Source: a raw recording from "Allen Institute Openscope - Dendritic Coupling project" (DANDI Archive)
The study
Awake, head-fixed mice, free to run on a wheel, watch visual sequences to which they were habituated and whose patterns are violated in later sessions. Two depths of a visual cortical area are imaged together to ask whether coupling between apical dendrites and cell bodies depends on how well visual input matches predictions.

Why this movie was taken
It is one of many recordings, not selected for any event. Male mouse 660986 (Rbp4-Cre;Camk2a-tTA;Ai93, 84 days old), posteromedial visual area; GCaMP6f in layer 5 pyramidal neurons, brighter when calcium rises with activity. Left: nominal depth 10 µm, aimed at apical dendrites. Right: 355 µm, aimed at cell bodies. A bright cell may ghost at the same spot in the other panel. Two-photon, 11.2 Hz, motion-corrected and denoised by the authors, 3 raw frames averaged per frame; 160 frames, 0 to 42.55 s. Contrast is fixed but separate for each panel (gamma 0.7). Scale not recorded. Gabor sequences run throughout (four 0.3 s images, then 0.3 s blank, every 1.5 s); pattern-violating sequences at 7.9-12.1 s and 34.9-39.1 s. Recorded running speed is 0 cm/s throughout.

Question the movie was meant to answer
How does activity in each plane vary over time, and does it differ between regular and pattern-violating sequences?

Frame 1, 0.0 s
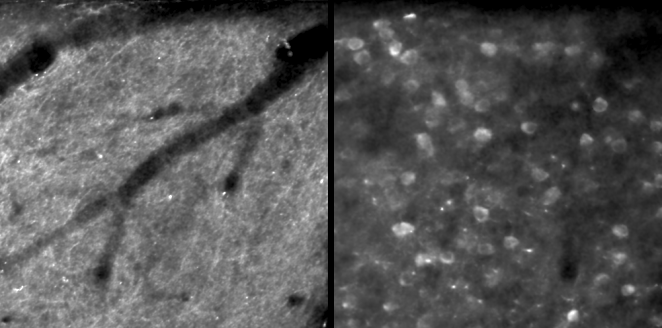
Layer 5 pyramidal neurons connect the two planes: their cell bodies lie in the deep plane, and each normally sends an apical dendrite up to branch into a tuft in layer 1. The basal dendrites and soma integrate much of the local and sensory input, while tufts receive many long-range feedback inputs. In other work, back-propagating spikes and dendritic calcium spikes link these compartments, and the experiment asks whether that coupling changes when an image sequence breaks its learned pattern. GCaMP6f reports the resulting calcium, lagging behind the spikes and outlasting them.

At this moment the mouse is still and the familiar sequences are running. Many somata show a cytoplasmic rim around a dimmer nucleus, as expected for an indicator largely excluded from the nucleus. A few are brighter, but one frame cannot separate recent firing from higher expression. The small bright spots and short streaks between them are probably dendrites crossing the plane. Near the surface, tufts form a dense mesh in which no long branch clearly stands out, so this looks like a baseline without widespread dendritic activation. Blood vessels are dark because plasma carries no indicator, and vessels above probably shade some of the deep tissue.

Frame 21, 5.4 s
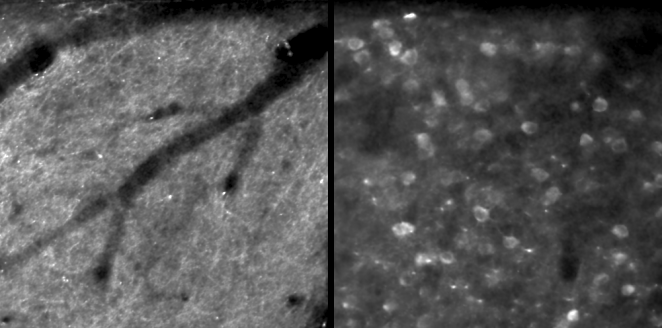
Layer 5 firing is brief and confined to a few neurons at a time while the familiar sequences run, with no wave across the population. A soma near the middle of the deep plane, bright at the start, loses most of its extra signal within 0.3 s and stays faint, so part of its earlier brightness was calcium left from recent spikes. The strongest burst comes at 1.1 s, when a soma at the field's lower edge jumps to near saturation together with a process leaving it, and a second soma near the upper vessel-shaded edge follows at 1.3 s. Another soma flares at 1.9 s, and several well-separated cells rise more weakly around 4 s. A body at the upper edge jumps at 4.5 s. Most fall steeply within half a second and then decay over a second or two, as brief spike bursts followed by calcium clearance would.

In layer 1, one thin dendrite stands out at 0.8 s and then fades into the mesh, while a short bright segment present at the start is gone. These are probably local or single-cell dendritic calcium events; neither can be traced to a soma. A patch matching the lower-edge soma at 1.3 s is probably its ghost. With so few events, locking to particular images cannot be judged.

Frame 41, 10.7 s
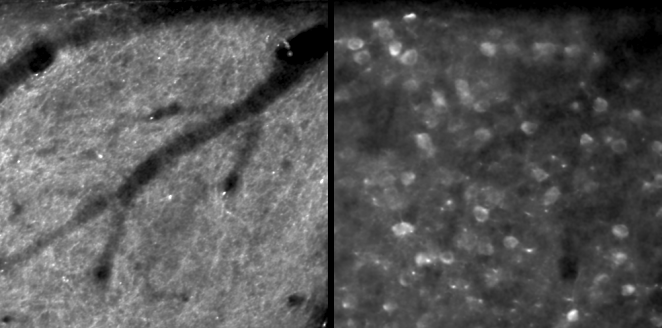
Layer 5 shows only small, local calcium events as the pattern-violating sequences begin at 7.9 s, with no obvious population response. A body at the upper edge of the deep plane brightens at 8.0 s and fades over the next two seconds, and a weaker patch rises in the lower central part at 8.3 s. The upper-edge cell had already brightened around 6.2 s during regular sequences, and its new rise comes about 0.1 s after block onset, so violation need not be the cause. Most other bright somata barely change, which points to resting GCaMP6f level more than recent bursts, although steady firing remains possible.

In layer 1, a thin branch and a few separate short segments light up at 8.3 s and are lost in the mesh by 8.8 s. They are scattered and faint, so they look like single-branch or single-cell events rather than a widespread dendritic calcium spike across tufts.

This does not mean that the neurons ignore the violation. A small or sparse response would be hard to see by eye, and testing for it would need traces averaged over many violations. The motionless mouse also removes running as a source of changing drive.

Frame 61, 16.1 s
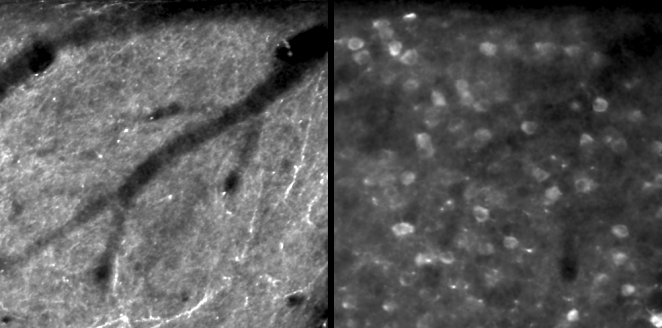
Layer 5 now shows its first clear large-scale dendritic event. From 15.8 s, peaking at 16.1 s, several long tuft branches switch on together across one side of layer 1. Such long branches stand out because calcium rose along much of their length, unlike the earlier isolated segments. The simplest reading is the tuft of one neuron, or a few, invaded by a dendritic calcium spike or a back-propagating burst; these frames cannot show which started it.

Until then, firing stays sparse. Inside the violating block, an edge soma flares at 11.2 to 11.5 s while one thin branch near the opposite edge of layer 1 lights up. After the block, a soma near one side bursts strongly at 12.8 s, the upper-edge body brightens at 13.6 s, two distant somata flare at 14.5 to 14.7 s, and a central soma at 15.0 s. A short branched dendrite near the upper vessel brightens with the 14.5 s pair, but cannot be traced to either.

A soma at the far corner brightens sharply at 16.1 s alongside the long branches, but no trunk links them, and the parent soma may lie outside the field. The tuft event comes about 4 s after the violating block ended, so it is unlikely to be a direct response to violation.

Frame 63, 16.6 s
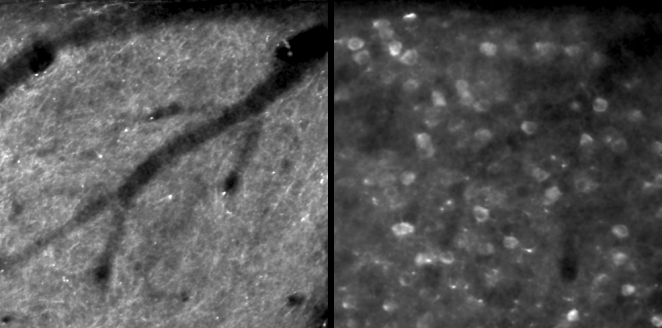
The tuft event ends almost as quickly as it began. The long layer 1 branches are already much dimmer at 16.3 s and have nearly sunk into the mesh by 16.6 s, with only faint traces left of the brightest ones. They fade together, which fits one brief, shared burst or dendritic spike followed by calcium clearance, rather than sustained firing or separate local inputs. Thin dendrites probably clear calcium fast because they have much membrane for little volume, so GCaMP6f's own kinetics may set much of this decay. The tissue did not slip out of focus, since vessel edges and the small bright spots beside them are unchanged.

In the deep plane, the corner soma that brightened with the tufts also dims, as does a ring-shaped soma toward the same side. This matched timing makes either a possible parent, but coincidence remains possible because no trunk is visible. Most other somata hold steady, so the event did not recruit the wider population.

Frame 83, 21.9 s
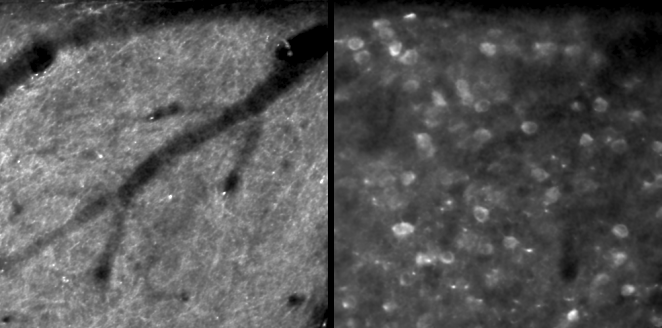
Layer 5 returns to sparse, staggered firing during the regular sequences, now without a matching tuft event. One soma near the vessel-shaded side peaks at 17.7 s, another across the field at 17.9 s, and a third at the side edge in the same 0.27 s step. All three lose half of their extra signal in about 0.5 s and nearly all of it within two seconds. This shared decay fits short bursts followed by similar calcium clearance, so it gives no sign that one cell fired much longer than the others. The near coincidence may reflect shared input or chance.

A soma just beside the first then brightens at 19.5 to 19.8 s, and a ring-shaped one near the corner at 20.1 to 20.3 s, each back near its earlier level within half a second. By 21.9 s the deep plane is quiet, with only its steadily bright somata standing out.

In layer 1, a last short bright segment is gone by 17.4 s and no long branch lights up again. Somatic activity here therefore occurs without visible large-scale tuft calcium, although these neurons' tufts may lie outside the imaged field, or their spikes may fade before reaching layer 1.

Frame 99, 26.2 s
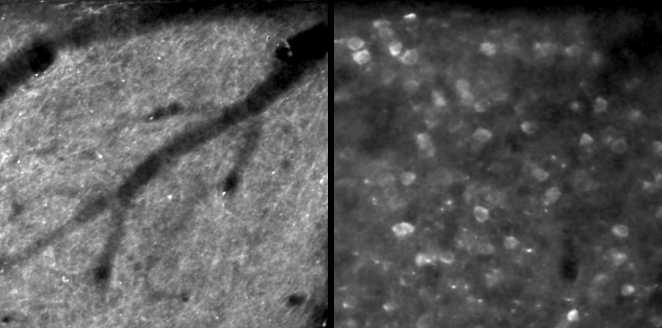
Layer 5 keeps firing one neuron at a time during the regular sequences. After a quiet spell, a small soma or thick process near the vessel-shaded side brightens for a moment at 23.8 s. A soma in the upper central part of the deep plane then holds a steady, moderate signal until 24.4 s, rises at 24.6 s, peaks at 24.9 s and has lost about three quarters of that rise by 25.4 s. That decay within about half a second fits a short spike burst, with little further firing. At 26.2 s a soma near the corner brightens sharply, while the cell almost touching it barely changes. This contrast points to calcium entry in that one neuron, not a focus shift or a shared rise in local signal.

In layer 1 the tuft mesh stays near baseline and no long branch lights up with any of these flares, so the large tuft event near 16 s remains an exception. The flares involve different cells, which gives no evidence of a shared response to the repeating images.

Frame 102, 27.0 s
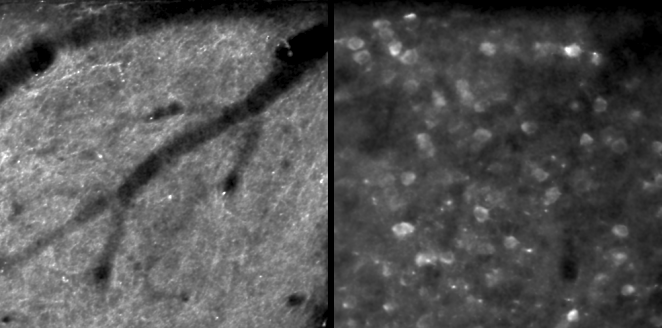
Layer 5 now shows a sharp somatic burst coinciding with dendritic calcium in layer 1. A soma near the vessel-shaded edge is unremarkable through 26.8 s, then becomes one of the brightest cells by 27.0 s, so its calcium rose within a single 0.27 s step, as expected for a burst of several spikes. A neighbouring cell and a small spot beside it brighten at the same moment. The spot and a faint thread between them are probably a dendrite of the first cell, but the neighbour may also have fired.

Also at 27.0 s, a thin, branched dendrite lights up in layer 1, a smaller event than the one near 16 s. It lies well to the side of the flaring soma, so it is not that cell's ghost. It could belong to the same neuron, but no trunk links them and coincidence remains possible.

The corner soma that flared at 26.2 s has already faded, which fits one short burst.

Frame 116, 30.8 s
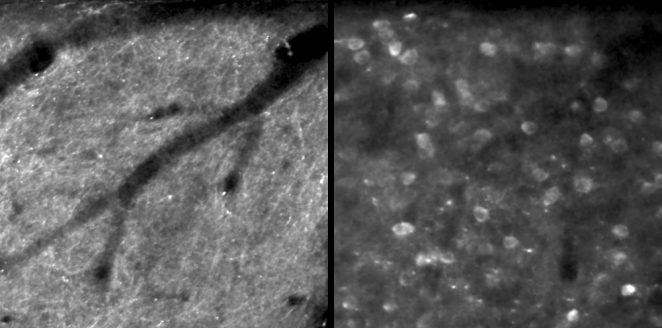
Layer 5 tufts fire again at 28.1 s, and along branches that have fired before. The thin branch from 27.0 s brightens further at 27.3 s, joined by short segments nearby, and all are nearly lost in the mesh by 27.6 s. At 28.1 s several long branches light up along one edge of layer 1, then fade within half a second. About three quarters of this lit area was also lit at 16.1 s, so part of the same tuft or tufts has probably been reactivated. The corner soma that flared at 16.1 s stays at baseline this time, which weakens it as the parent of these branches. A compact spot and a soma elsewhere in the deep plane brighten in the same step and are alternatives, but no trunk links them.

The edge soma that burst at 27.0 s decays more slowly and has lost about two thirds of its rise by 28.4 s, along with the small spot beside it, which supports that spot being its dendrite. A tight cluster of somata and processes peaks at 29.4 s, and a soma near the far corner at 30.0 s, strongly enough to reveal faint processes. Its matching patch in layer 1 is probably a ghost. No long tuft branch accompanies these two flares. By 30.8 s a previously faint ring-shaped soma has switched on.

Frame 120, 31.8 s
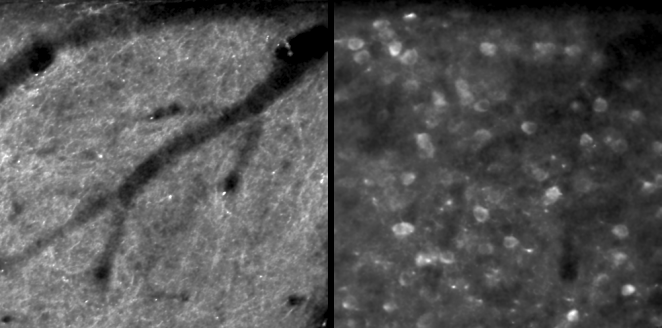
Layer 5 produces the largest dendritic event so far, and at least two groups of tuft branches appear to take part in sequence. At 31.0 s, long layer 1 branches light up near one edge, with shorter segments across much of the field. By 31.3 s these have begun to fade, while different branches peak farther down, so this looks like several neurons firing in near succession rather than one tuft. Nearly all have sunk into the mesh by 31.8 s. Steady vessel edges argue against a focus shift.

Deep activity shows a similar order: an edge soma flares at 31.0 s, then a central one rises at 31.3 s, peaks near 31.6 s and dims more slowly than the dendrites. The edge soma lies roughly below the first branches, making it a possible parent, though some ghosting is possible there. Back-propagating bursts or dendritic spikes could explain the pairing, but neither is resolved. Most somata stay steady.

The event precedes the next violating block, with the mouse not running, so neither violation nor running explains it; shared input or an arousal change might.

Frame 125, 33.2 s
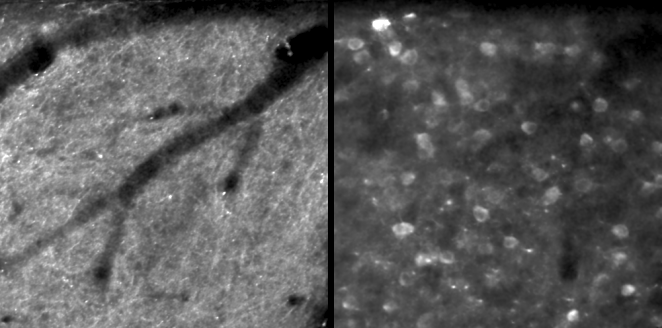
Layer 5 drops back to sparse, single-cell firing after the large dendritic event. The central soma that peaked near 31.6 s keeps dimming and is close to its surroundings by 33.2 s. This takes over a second, much longer than the tuft branches took to fade, probably because a soma has more volume per unit of membrane and so clears calcium more slowly; some continued firing could also have stretched the decay.

A soma at the vessel-shaded edge is unremarkable through 32.6 s, then becomes the brightest cell in the deep plane at 32.9 s and stays so at 33.2 s. Its close neighbours hold steady, so this is a strong burst in one neuron, probably with several spikes. The blurred patch that appears at the matching spot beside the superficial vessel is best read as its ghost, not dendritic calcium.

No long tuft branch lights up with this burst, so strong somatic firing again occurs without visible large-scale layer 1 calcium. It falls before the violating block, so it cannot be a violation response.

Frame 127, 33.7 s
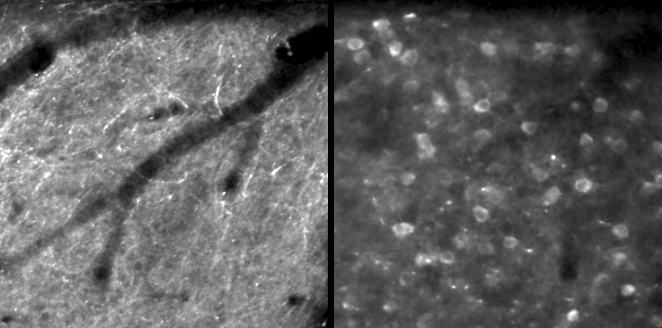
Layer 5 fires a third widespread dendritic event, this time with cell bodies and dendrites rising in both planes within one 0.27 s step. At 33.5 s layer 1 is still at baseline. By 33.7 s long, thin branches and shorter segments stand out on both sides of the large vessel, so more than one tuft is probably active.

In the deep plane, two well-separated ring-shaped somata switch on most clearly at the same step, and several other somata and processes rise more weakly. The active deep area is larger than in any earlier frame, so this is a shared recruitment of several cells, not a single neuron's burst. A small spot also brightens sharply. It is probably a dendrite seen in cross-section, perhaps the apical trunk of a deeper neuron, which would explain tufts whose parent soma is not in view. Shared timing fits bursts coupling soma and tuft, but no branch can be traced to a cell, and the order within the step is unresolved.

The edge soma has meanwhile dimmed markedly, so its burst had probably ended before this event. The next violating block has not begun, so violation cannot be the cause; shared input or a change in arousal might be.

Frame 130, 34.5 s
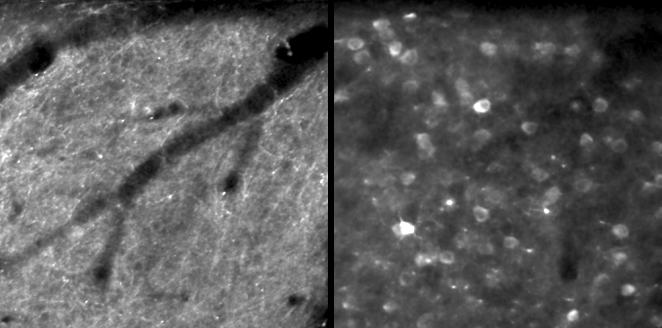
Layer 5 carries the dendritic event to a peak at 34.0 s, when the layer 1 branches that lit up at 33.7 s brighten further and new segments join them on both sides of the large vessel. They are fading by 34.3 s and nearly lost in the mesh by 34.5 s.

One of the two ring-shaped somata from 33.7 s, the more central one, climbs to near saturation at the same 34.0 s peak and is still bright at 34.5 s, consistent with a strong burst and slow somatic clearance. Its rise follows the same two steps as the branches, and it lies roughly below some of them, so it is a good candidate parent, though no trunk is visible. Ghosting might add a patch there, but not long branches. The other ring-shaped soma was brightest at 33.7 s and dims while this one flares, so the active cells peak at slightly different times.

Two compact spots also brighten, at 34.0 and 34.3 s; the second has a thin side thread, which supports reading these as dendrites, perhaps trunks of deeper neurons. At 34.5 s another soma flares, revealing its proximal dendrites, as the tufts fade. All this still precedes the violating block at 34.9 s.

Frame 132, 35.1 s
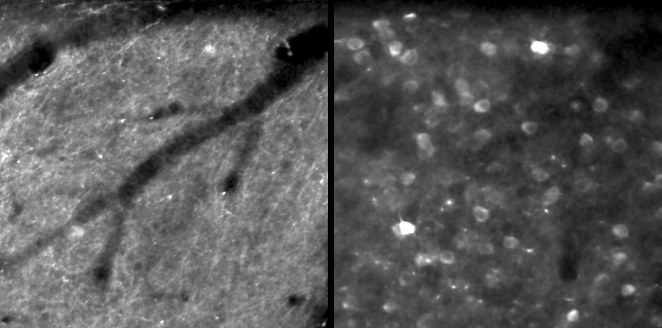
Layer 5 moves from the widespread dendritic event back to strong firing in single neurons, just as the violating block begins at 34.9 s. A soma near the vessel-shaded edge jumps by 34.8 s and is slightly brighter still at 35.1 s, while its neighbours hold steady, which fits a strong, possibly continuing burst in one cell. Its rise is already visible around block onset, so with GCaMP6f's lag a violation response is unlikely.

A thin, branched layer 1 dendrite near the upper vessel lights up at the same step and is fading by 35.1 s, and short segments farther across layer 1 do the same. They are mostly different from the branches lit at 34.0 s. The main branch lies to the side of the flaring soma, so it is not its ghost and could be part of its tuft, but no trunk links them. The round patches matching the two brightest somata are probably ghosts.

The soma that flared at 34.5 s peaks at 34.8 s and is still very bright at 35.1 s, suggesting repeated spikes or slow clearance. The central soma and the two compact spots from the earlier event fade, consistent with calcium clearance as their bursts end.

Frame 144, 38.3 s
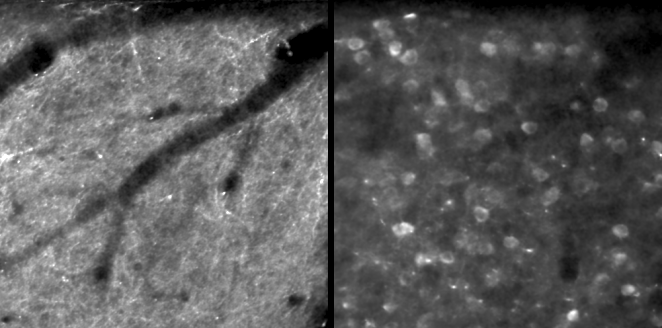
Layer 5 tufts fire twice during the violating block while the somata mostly quieten. The two somata at or near saturation at 35.1 s dim steadily and are close to their resting level by about 36.7 s, as expected if their bursts have ended and calcium is being cleared. The round patches at matching spots in layer 1 vanish with them, which supports reading those as ghosts.

At 37.2 s several branches light up around a side branch of the large vessel and are lost in the mesh by 37.7 s, without an obvious somatic flare. A compact spot in the deep plane brightens with them and peaks at 37.5 s. The same spot brightened at 28.1 s, when a few of these branches were also active, so it may be a trunk, although it brightened alone at 12.0 s. At 38.3 s different branches, well apart from the first, light up near the upper vessels and at one edge, so more than one tuft is probably active. Two cell bodies at the field's edges and compact spots, probably dendrites, brighten at that step, but no trunk links them to the tufts.

These are the first multi-branch tuft events within a violating block; the earlier block showed only isolated thin branches. Larger events preceded this block, however, so a violation response remains unproven.

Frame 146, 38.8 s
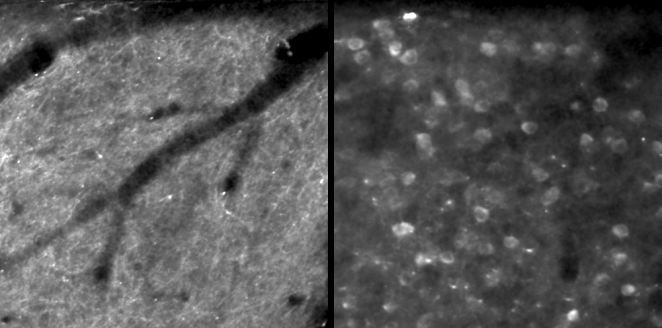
Layer 5 tufts end their second burst of the violating block just before one cell body bursts on its own. The layer 1 branches lit at 38.3 s stay visible at 38.5 s, when a short segment just below the large vessel and a thin branch beside it become more distinct. Nearly all have sunk into the mesh by 38.8 s. The late segments suggest a slightly staggered event, perhaps in more than one neuron, before rapid dendritic clearance.

In the deep plane, a soma at the vessel-shaded edge, barely raised at 38.5 s, jumps from a thin bright streak to a near-saturated body by 38.8 s, while its neighbours hold steady. A rise this abrupt fits a short burst of spikes rather than a slow build-up. The soma at the side edge dims with the tufts, and a compact spot near it peaks at 38.5 s and then dims too. That shared timing fits a link between them, but no trunk confirms it.

The edge soma's late rise falls within the violating block, but the same cell jumped in this way at 4.5 and 13.6 s during regular sequences, so it gives no evidence of a violation response.

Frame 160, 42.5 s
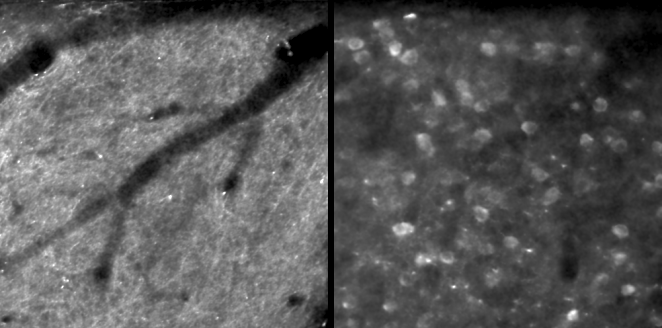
Layer 5 returns to sparse firing as the violating block ends at 39.1 s and regular sequences resume. The edge soma near saturation at 38.8 s dims gradually and is back to its usual narrow streak by about 41.2 s, as expected if its burst ended and calcium was cleared slowly. A soma in the lower central part of the deep plane then peaks at 40.1 s and has lost most of its rise by 40.7 s. Two cells farther up brighten at 40.4 s: the upper one fades within half a second, while the other peaks at 40.7 s and fades more slowly. All fit short spike bursts in close succession, and most neighbours hold steady.

In layer 1, the last thin branch below the large vessel sinks into the mesh, and no new long branch lights up with any of these flares.

Over the whole recording, single-cell firing continues in both conditions, while widespread tuft events are brief and come mostly from 27 s on. They occur before and within the second violating block, and the first block shows only isolated thin branches. This points more toward a slow change in brain state or shared input than violation itself, though two blocks cannot settle this.

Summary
Layer 5 pyramidal neurons integrate input at the soma and in an apical tuft in layer 1. Spikes travelling up and dendritic calcium spikes can link the compartments, and GCaMP6f reports the resulting calcium. Here somata mostly fired sparsely, one or a few at a time: strong flares came at 1.1, 12.8, 17.7-17.9, 24.9, 27.0, 30.0, 32.9 and 34.8 s while most neighbours held steady. Many somata kept a stable brightness throughout, probably reflecting expression or resting calcium.

Layer 1 was usually an even mesh, but long tuft branches lit up together at 15.8-16.3, 28.1, 31.0-31.3, 33.7-34.3, 37.2-37.5 and 38.3-38.5 s, with smaller branched dendrites at 14.7, 27.0-27.3 and 34.8 s. These signals mostly faded within half a second, whereas strong somatic signals often lasted a second or more. The 33.7 s event was the largest in both planes: two ring-shaped somata and several weaker cells rose with the branches, one of the two reached near saturation at the 34.0 s peak, and another soma flared at 34.5 s as the tufts faded. By 42.5 s both planes were back near their starting state.

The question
The movie answers this partly. It shows clearly how activity varies: somatic firing is mostly sparse, while tuft events are brief and mostly come from 27 s on. It does not establish a difference between sequence types. The first violating block held only small events: isolated thin branches at 8.3 and 11.2 s, and single somata at 8.0 and 11.5 s. The second contained tuft events (37.2 and 38.3 s) and a somatic burst (38.8 s), but larger events came during regular sequences (16.1, 31.0 and 34.0 s), and the 38.8 s cell also burst during them. Averaged over time, the active area in each plane was not larger during violating sequences. In another Gabor recording from this mouse, the large tuft events also all fell in regular sequences. With two blocks, a drift in brain state could produce this pattern. Aligned traces from many violations are needed; in primary visual cortex such averages do show differences between pattern-matching and pattern-violating sequences (PMC10860604).

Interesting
1. Most tuft events come after 27 s and involve separate branches in near succession, without running. This could mean a shared arousal change or feedback input. I am fairly sure of the clustering in this clip, but not its cause. Pupil recordings and longer sessions, or silencing of feedback axons, would test it.

2. Some branches fire repeatedly: about three quarters of the area lit at 28.1 s was also lit at 16.1 s, yet the corner soma that flared with them the first time stayed silent the second time. In addition, strong somatic bursts often lack visible tuft calcium (32.9-33.2 s), whereas tufts at 37.2 s lit up without an obvious somatic flare. In primary visual cortex, tuft transients were about 60% as frequent as somatic ones, and almost all also appeared in proximal compartments (PMC6974354), so unseen parents are the likelier reading for tufts without somata. I am confident of the mismatch but not of decoupling within one cell. Sparse labelling, with soma, trunk and tuft of the same neuron imaged, would test it.

3. Compact deep-plane spots brighten with the 34 s tuft event, and another does so at 28.1 and 37.5 s. They may be trunks of deeper layer 5 neurons, making the unseen population a source of these tufts. My confidence is moderate, because one spot also brightened without tufts (12.0 s). A structural z-stack tracing the spots in both directions would test it.

